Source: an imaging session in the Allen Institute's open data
# When a mouse quits its task, inhibitory neurons in visual cortex keep seeing but lose most of their climb before each picture

For forty minutes, a mouse on a running disc watched pictures flash past and licked for water when the picture changed. It tended to brake a little ahead of each flash, and more than a third of the inhibitory neurons imaged in its primary visual cortex grew more active at that moment. Then the mouse gave up. The pictures kept coming for twenty minutes more, and it alternated between sprinting and standing still.

That accident partly separates three influences on cortical inhibition: what is on the screen, whether the animal is moving, and whether it is working. After quitting, the running mouse's neurons lost most of their early rise before each picture, yet kept their information about it. Standing still did something different. It weakened the response to each flash and added a faint echo, while the picture stayed identifiable over several flashes.

## The circuit and the experiment

Cortical inhibitory neurons come in several families, known from other work. Parvalbumin cells inhibit the cell bodies of excitatory neurons, and somatostatin cells inhibit their dendrites. VIP cells mainly inhibit somatostatin cells, which inhibit them in return. Layer 1, at the surface, holds further types, including neurogliaform cells. Which family is active helps decide which inputs an excitatory neuron can respond to.

In this four-month-old female, the calcium indicator jGCaMP8s was targeted to all inhibitory neurons, so no cell's family is known. The account covers 493 cells in a column 400 µm wide, at eight depths from 36 to 302 µm, each sampled about eleven times a second. Activity is given as ΔF/F, the change in fluorescence relative to a cell's baseline. Visual responses began within about 50 ms of the recorded image onset throughout the hour.

The task used eight natural images, which at this stage of the Allen Institute protocol are familiar from training. One image was shown for 250 ms every 750 ms, with grey between, until another replaced it. On 188 occasions a flash was omitted. Five minutes of grey screen came before and after the task, and a five-minute film ended the session.

The mouse reported 63 of 77 changes in the first twenty minutes, 45 of 95 in the second, and 2 of 97 in the third. It licked on only 1 of 39 sham changes, although premature licks cut short about half of all trials. "Working" below means the first forty minutes. Stray licks continued afterwards, mostly in mid-sprint and unrelated to the flashes.

## Gaps drive the upper cells, and images drive a deeper group

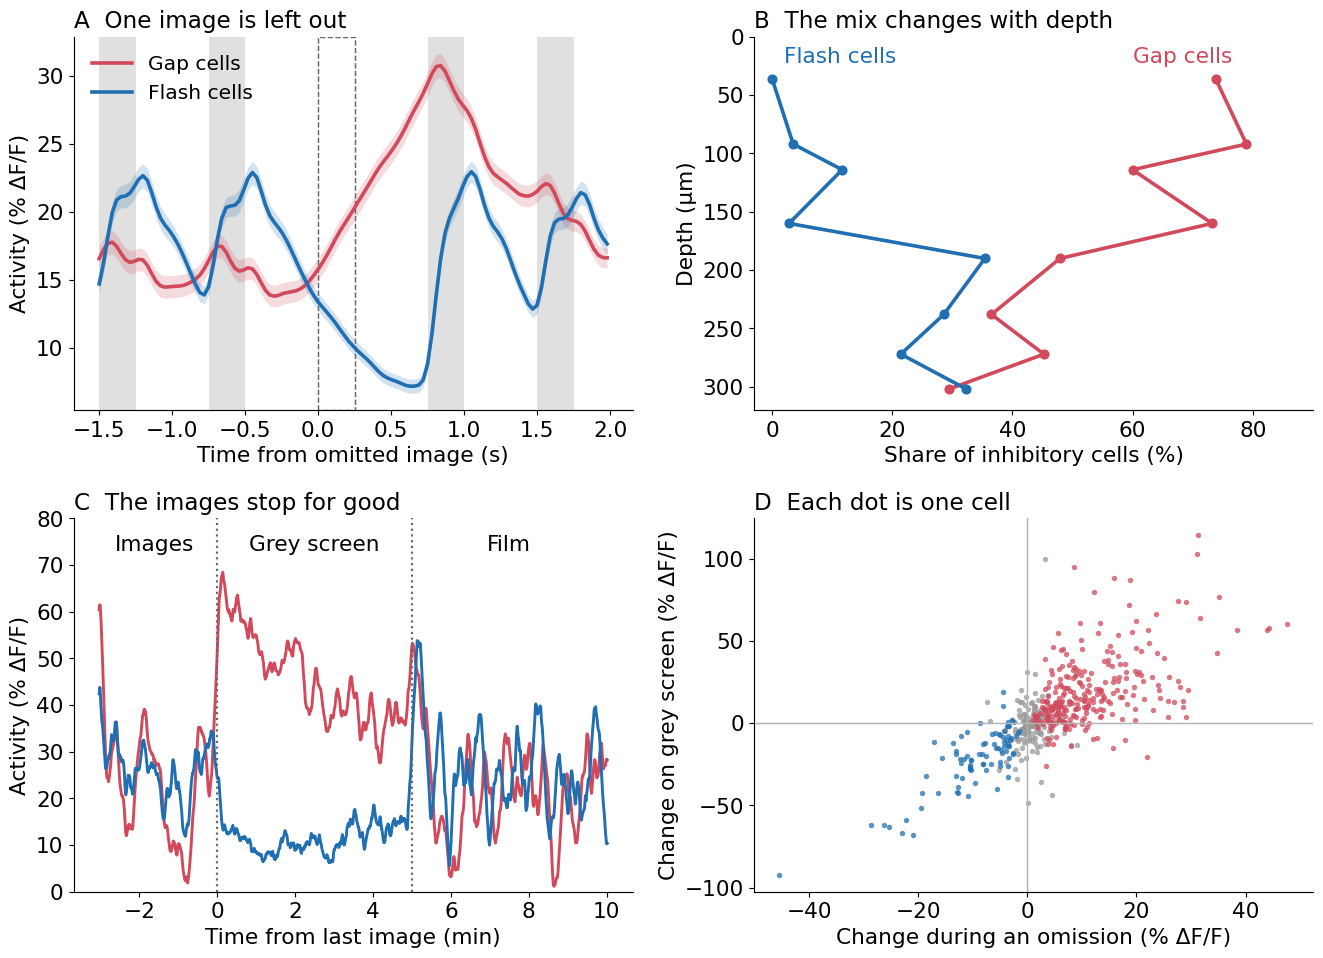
An omitted image pulls the population in two directions (panel A; in all figures, grey bars mark images). During the long gap, 268 cells (54%) became more active, by a median of 9% ΔF/F. I call them gap cells. Another 86 (17%) sank, by a median of 8% ΔF/F. All 86 were excited by images, so I call them flash cells. The other 139 did neither, although most responded to images. These names mark the two sides of a continuum, but a cell's place on it was very stable: alternate omissions gave nearly the same values (correlation 0.96).

The mix changed between 160 and 190 µm (panel B), which is also where the microscope's two beams meet, so the step's sharpness is uncertain. Above it, 71% of cells were gap cells and 5% were flash cells. Below it, the shares were 40% and 29%. At 36 µm, in layer 1, 31 of 42 cells were gap cells and none was a flash cell. The gradient held among the brightest cells, and also when all the glow from surrounding fibres was subtracted.

Gap cells resemble VIP cells, which are known to ramp up between familiar images and through omissions (Garrett et al., 2020, eLife). But VIP cells make up only about a fifth of the inhibitory neurons in layers 2 and 3 (PMC4460767). Even allowing for imaging's bias towards active cells, 54% is probably too many for one family. The ramp seems to be widely shared among superficial inhibitory neurons, including those of layer 1. My guess is that flash cells are largely somatostatin cells, with some parvalbumin cells.

## The omission response looks like the start of a response to blankness

A cell that signals a broken prediction should react when the image fails to arrive, and should settle soon after images stop. Gap cells did neither. In the running mouse they began climbing about 0.3 s before the image was due. They passed that moment without a step and continued at a little over 20% ΔF/F per second until the next image cut them off. Electrical recordings in this task show the same unbroken ramp in visual cortex (PMC12094227).

The end of the task showed where the ramp leads (panel C, which includes pauses). Counting only moments of running, gap cells went from 37% ΔF/F in the last five minutes of images to 64% in the first minute of grey. They were still at 47% in the fifth minute, and fell to 29% once the film was under way. Flash cells dropped from 37% to 12% and stayed low until the film restored them.

A cell's response to one missing flash predicted its response to five minutes of grey, at matched running speeds, with a rank correlation of 0.75 (panel D). It also predicted the cell's preference for the grey period before the task, when that day's rhythm had not yet begun (0.63). Against a fixed baseline, the median gap cell already preferred grey by about 8% ΔF/F then, compared with 14% after the task.

A likely mechanism is release from inhibition. High-contrast patterns are known to suppress VIP cells and excite somatostatin cells (Millman et al., 2020, eLife). Each image would recruit flash cells, which would hold gap cells down, and a blank screen would let gap cells escape. The slowly fading peak after the task may also include a rebound from stimulation, or arousal at the change of scene.

## The early climb shrinks when the mouse quits

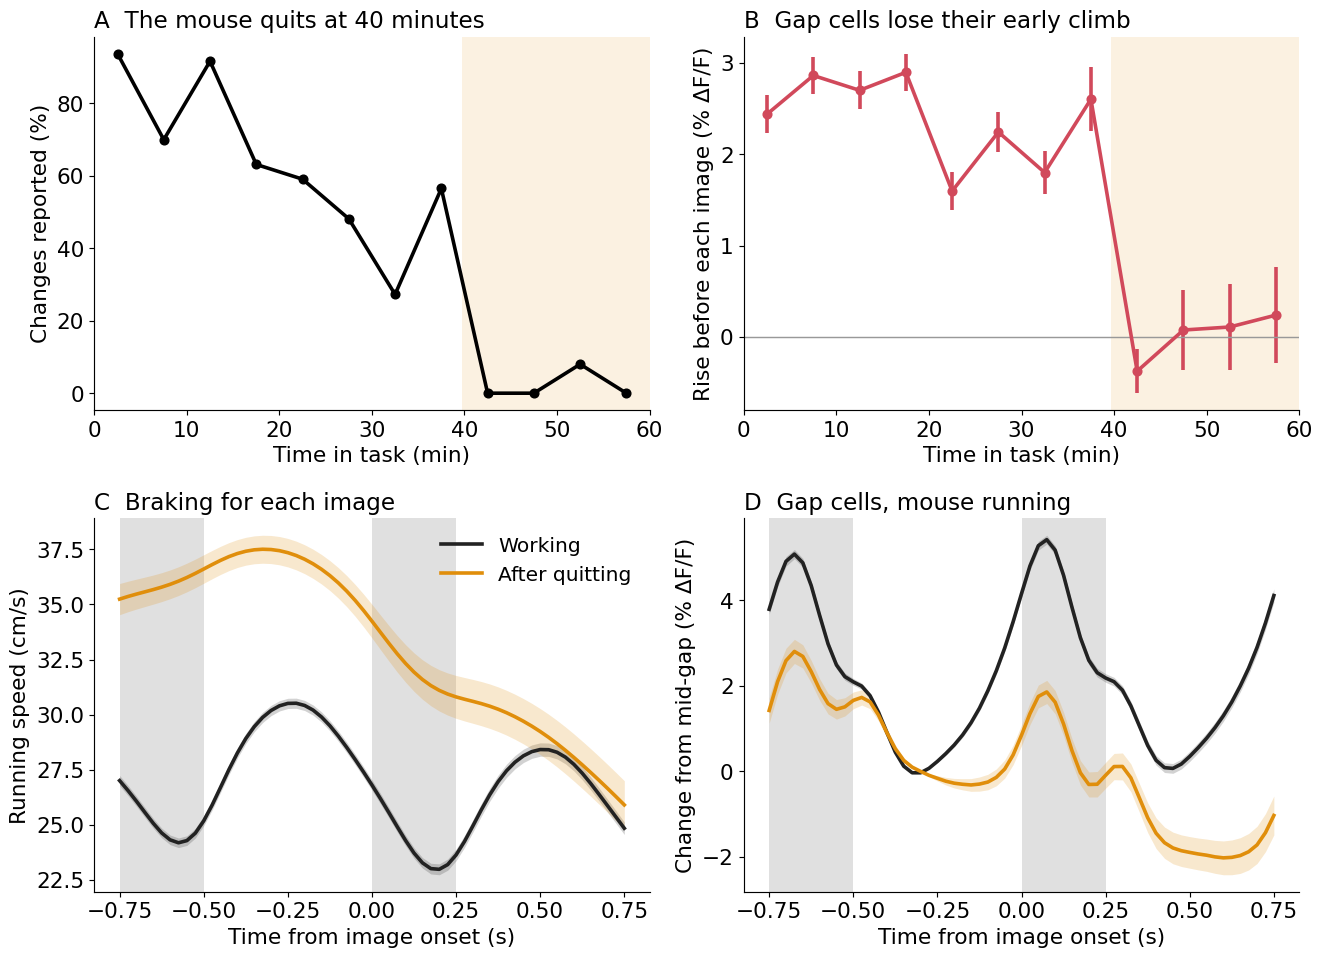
While it worked, the mouse ran in time with the screen (panel C). Its speed swung by 6.4 cm/s in each cycle, and it began braking about 0.2 s before each image. After it quit, the swing shrank to 1.6 cm/s.

Gap cells changed at the same time. In the working, running mouse they rose by 2.4% ΔF/F between the middle of each ordinary gap and the moment just before the next image. In the running mouse that had quit, the same measure was −0.1% (panels B and D). The drop was 2.5% ΔF/F, with a 95% interval of 1.9 to 2.9, and 88% of gap cells shared it. The neural data alone place the drop at 38 minutes, within two minutes of the end of regular reporting. Its abruptness argues against bleaching or slow drift of the focus.

The ramp was weakened and delayed, and a remnant survived. The 60 strongest gap cells kept about a third of their rise, as did the estimated spiking of gap cells overall. Given the longer gap of an omission, they still climbed by 10% ΔF/F, compared with 15% during work. Nor had they fallen quiet: they met each image at about 21% ΔF/F, against 20% during work, having dipped less after the last one.

The mouse ran faster after quitting, averaging 36 against 28 cm/s, but the loss appeared in every speed band. Allowing for movement, image and elapsed time left a drop of 1.4% ΔF/F (interval 0.6 to 2.2). Two results count against calling the climb a pure signal of attention. When the mouse stood still, gap cells rose by about 1.0% ΔF/F whether or not it had quit, partly through the echo described below. And during work the climb was no larger before reported changes than before missed ones (2.2% against 2.6%).

My interpretation is that the ramp has two parts. One is an automatic recovery from the last image, and it survives quitting. The other accompanies work, and could be either an extra drive before each flash or a deeper suppression after it. VIP cells receive frontal and cholinergic inputs that could supply such a drive. This session cannot tell expecting a picture from preparing to stop and lick, and the mouse quit only once.

## Running lifts flash cells mainly when there is something to see

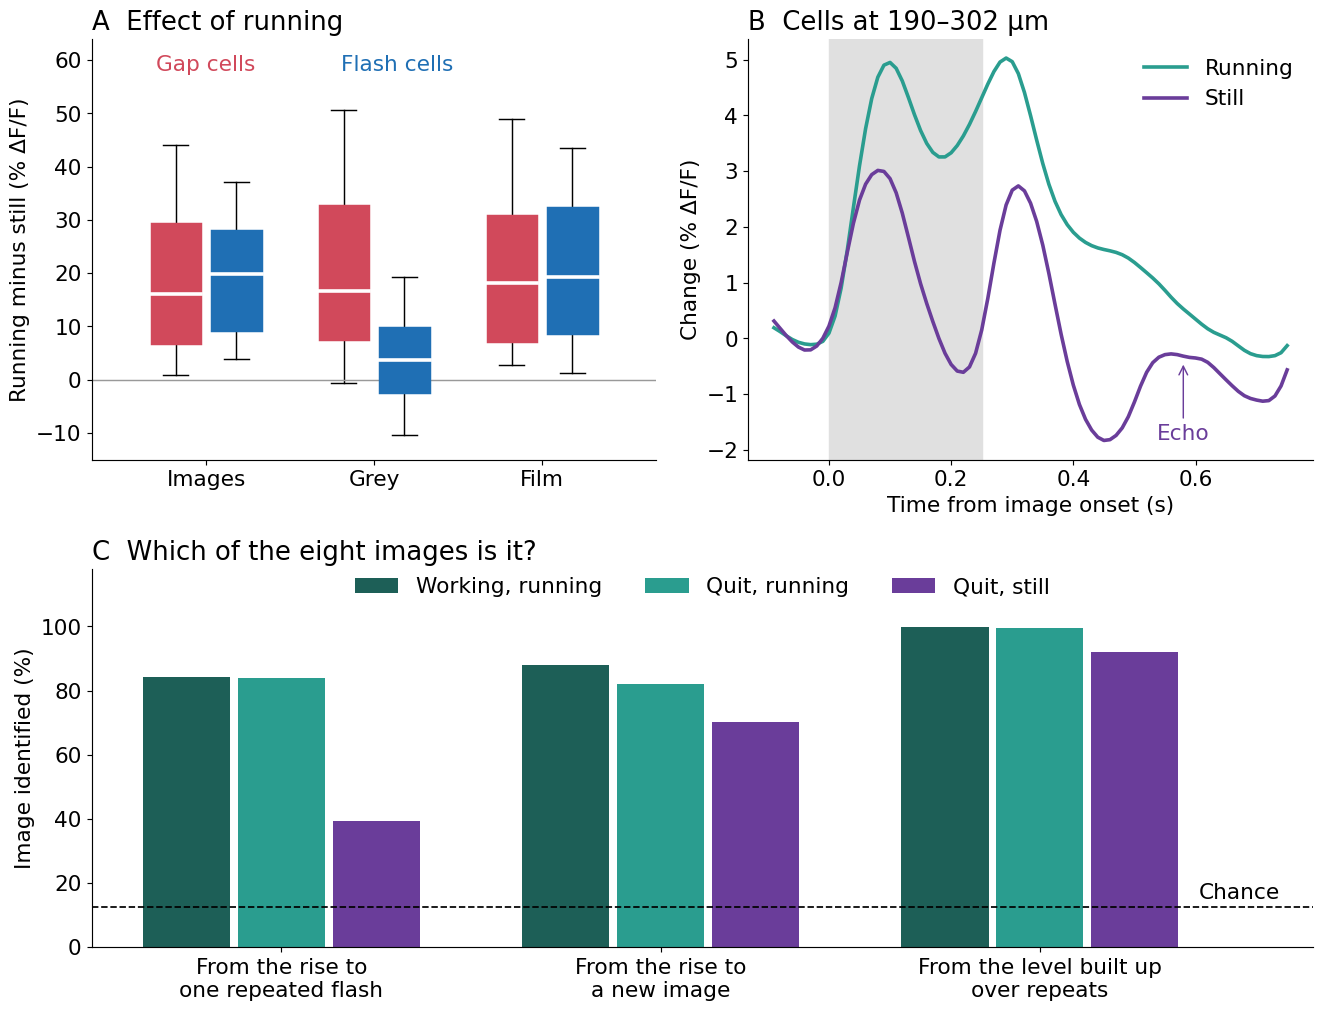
The stop-and-go running of the last twenty minutes moved nearly the whole population. Running raised activity in 410 cells (83%) and lowered it in 23 (5%). The median gain was 24% ΔF/F at 190 µm and deeper, and 10% above.

The two groups gained in different ways (panel A). Gap cells received about the same boost whatever the screen showed: a median of 16% ΔF/F with images, 16% with grey and 19% with the film. Flash cells gained about 20% with images or the film, but only 4% with grey. Movement of the brain under the microscope would not depend on the screen in this way, and the contrast survived full subtraction of the surrounding glow.

Running therefore seems to add drive to gap cells and to amplify the visual input of flash cells. A similar dependence on context is known in identified cells: VIP cells follow running even in darkness, whereas somatostatin cells do so mainly during visual stimulation (Pakan et al., 2016, eLife). This fits the guessed identities. The two groups are no simple seesaw, since running with images raised both.

## In the still mouse, each flash echoes and says less about the picture

Stillness changed the shape of the visual response (panel B). During running, the deeper cells peaked after image onset, stayed raised, and peaked again after the image disappeared. During stillness they peaked at 0.09 s, fell below their starting level while the image was still on, and peaked again at 0.31 s. Then came a third peak near 0.59 s, when nothing had happened on the screen for a third of a second.

This echo was detectable in about 60 cells across 429 still flashes, compared with 6 cells across as many running flashes. It was small, a median of 1.7% ΔF/F in those cells, and appeared in 17% of deeper cells against 6% of shallower ones. It occurred without licking and followed five of the eight images. Surrounding fibres carried it too, especially at depth. With their glow fully subtracted, 33 cells kept it and much of the depth bias went. On the grey screen the still mouse showed no comparable rhythm.

The three peaks are spaced at about 4 Hz, although the image's onset and offset can explain the first two. Oscillations at 3–5 Hz are known in mouse visual cortex, where they have been tied to the loop with the thalamus (discussed in PMC12894671), and familiar stimuli promote similar ones (PMC8018737). The echo may be one cycle of that rhythm, set off by an onset and offset that arrive one cycle apart.

Stillness also made each flash less informative (panel C). Of the 493 cells, 334 distinguished the images, but image identity explained a median of only 1.5% of the variance in their rise to a flash. A typical flash cell responded to nearly all eight. Together, though, the cells' rise to one repeated flash identified it 84% of the time in the working, running mouse, on trials not used to build the readout, where chance is 12.5%. After quitting, the same readout scored 85% during running and 41% during stillness.

The picture was not lost, however. The still mouse's cells identified 19 of 27 new images (70%), against 23 of 28 (82%) during running. And their level of fluorescence, which builds up over repeats, identified the image 92% of the time in stillness and almost always during running. Movement, or the arousal that accompanies it, thus strengthened a code that persisted without it. Weaker visual drive in stillness could explain this: flash cells rose about half as much to each repeat. So could changes in the pupil or eyelid, which I could not measure.

## Most adaptation takes one flash, and reported changes look like missed ones

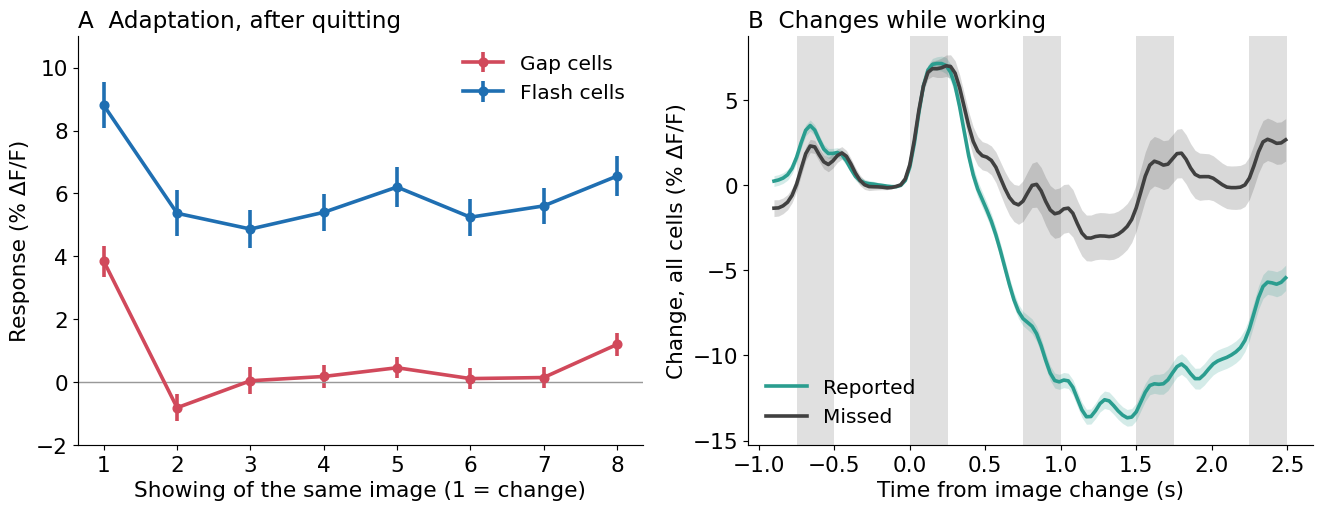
A new image evoked a mean response of 5.7% ΔF/F, against 2.1% for the same images after several repeats. The change gave the larger response in 272 cells and the smaller in 51. The period after quitting shows the time course with almost no rewards to confuse it (panel A). Flash cells fell from 8.8% ΔF/F on the first showing to 5.4% on the second and declined little further. Gap cells responded to the first showing (3.8%) and then, on average, hardly at all.

The extra response to a change was similar during work and after quitting, at 3.8% and 3.2% ΔF/F. Nor did responses wear out over the hour. During running, flash cells gave 6.2% ΔF/F in the first ten minutes and 7.6% in the last ten. Fast, image-specific adaptation of their excitatory inputs, which recovers while other images are shown, would produce this pattern.

The average response did not foretell the mouse's report (panel B). It was 5.9% ΔF/F for 95 reported changes and 6.2% for 54 missed ones, all during work and running. The mouse even braked on those misses, from 28 to 10 cm/s, and licked just too late on a third of them, so many were probably seen.

The large difference came afterwards. One to two seconds after a rewarded change, 412 cells were below their earlier level and only 9 above it, and the population had dropped by 13% ΔF/F. This looks like a reward signal, but the mouse halts to drink, and 92 halts without licking produced a drop of 14%. Most of those ended sprints after quitting; the few, gentler ones during work gave about 6%. Stopping can account for much of the dip. The two patterns across cells matched only moderately (correlation 0.51), which leaves room for a separate effect of drinking.

## The upper cells fluctuate together as a sheet

With the average effects of images, running and licking set aside, the cells still fluctuated together. One shared fluctuation carried 22% of the remaining variance, and 96% of cells followed it in the same direction.

Sideways distance mattered little. Cells at similar depths correlated at 0.22 when within 75 µm of each other, and at 0.20 when 180–270 µm apart. Cells almost directly above one another but more than 180 µm apart in depth correlated at only 0.14. Gap cells alone gave the same pattern (0.31, 0.28 and 0.20). The sideways advantage belonged to the upper cells, which correlated at 0.26 over 180–270 µm, against 0.15 for deeper cells. Image preferences were only slightly more alike in cells aligned across depths than in cells far apart sideways (0.14 against 0.11).

Gap cells were the most tightly coupled group, at 0.25, compared with 0.15 among flash cells. Pairs drawn from the two groups still correlated positively, at 0.12, or 0.04 with the surrounding glow fully subtracted, so common input may mask any mutual inhibition. Horizontally spreading feedback and neuromodulatory axons could supply such input to a whole sheet of superficial cells. Differences in signal quality with depth may also contribute.

## What the session suggests

In this one mouse, the screen decided which inhibitory cells were active: a mostly deep minority for patterns, and a larger group, dominant near the surface, for blankness. Movement went with higher activity and a clearer response to each picture. Working went with a change in timing, a deeper dip and earlier climb between images. If many gap cells inhibit somatostatin cells, as VIP cells do, their early climb would free the dendrites of excitatory neurons just as the next picture arrives. That last step is a guess, because no excitatory neurons were recorded, and the climb came with neither a better picture code in the inhibitory cells nor a better chance of reporting a given change.

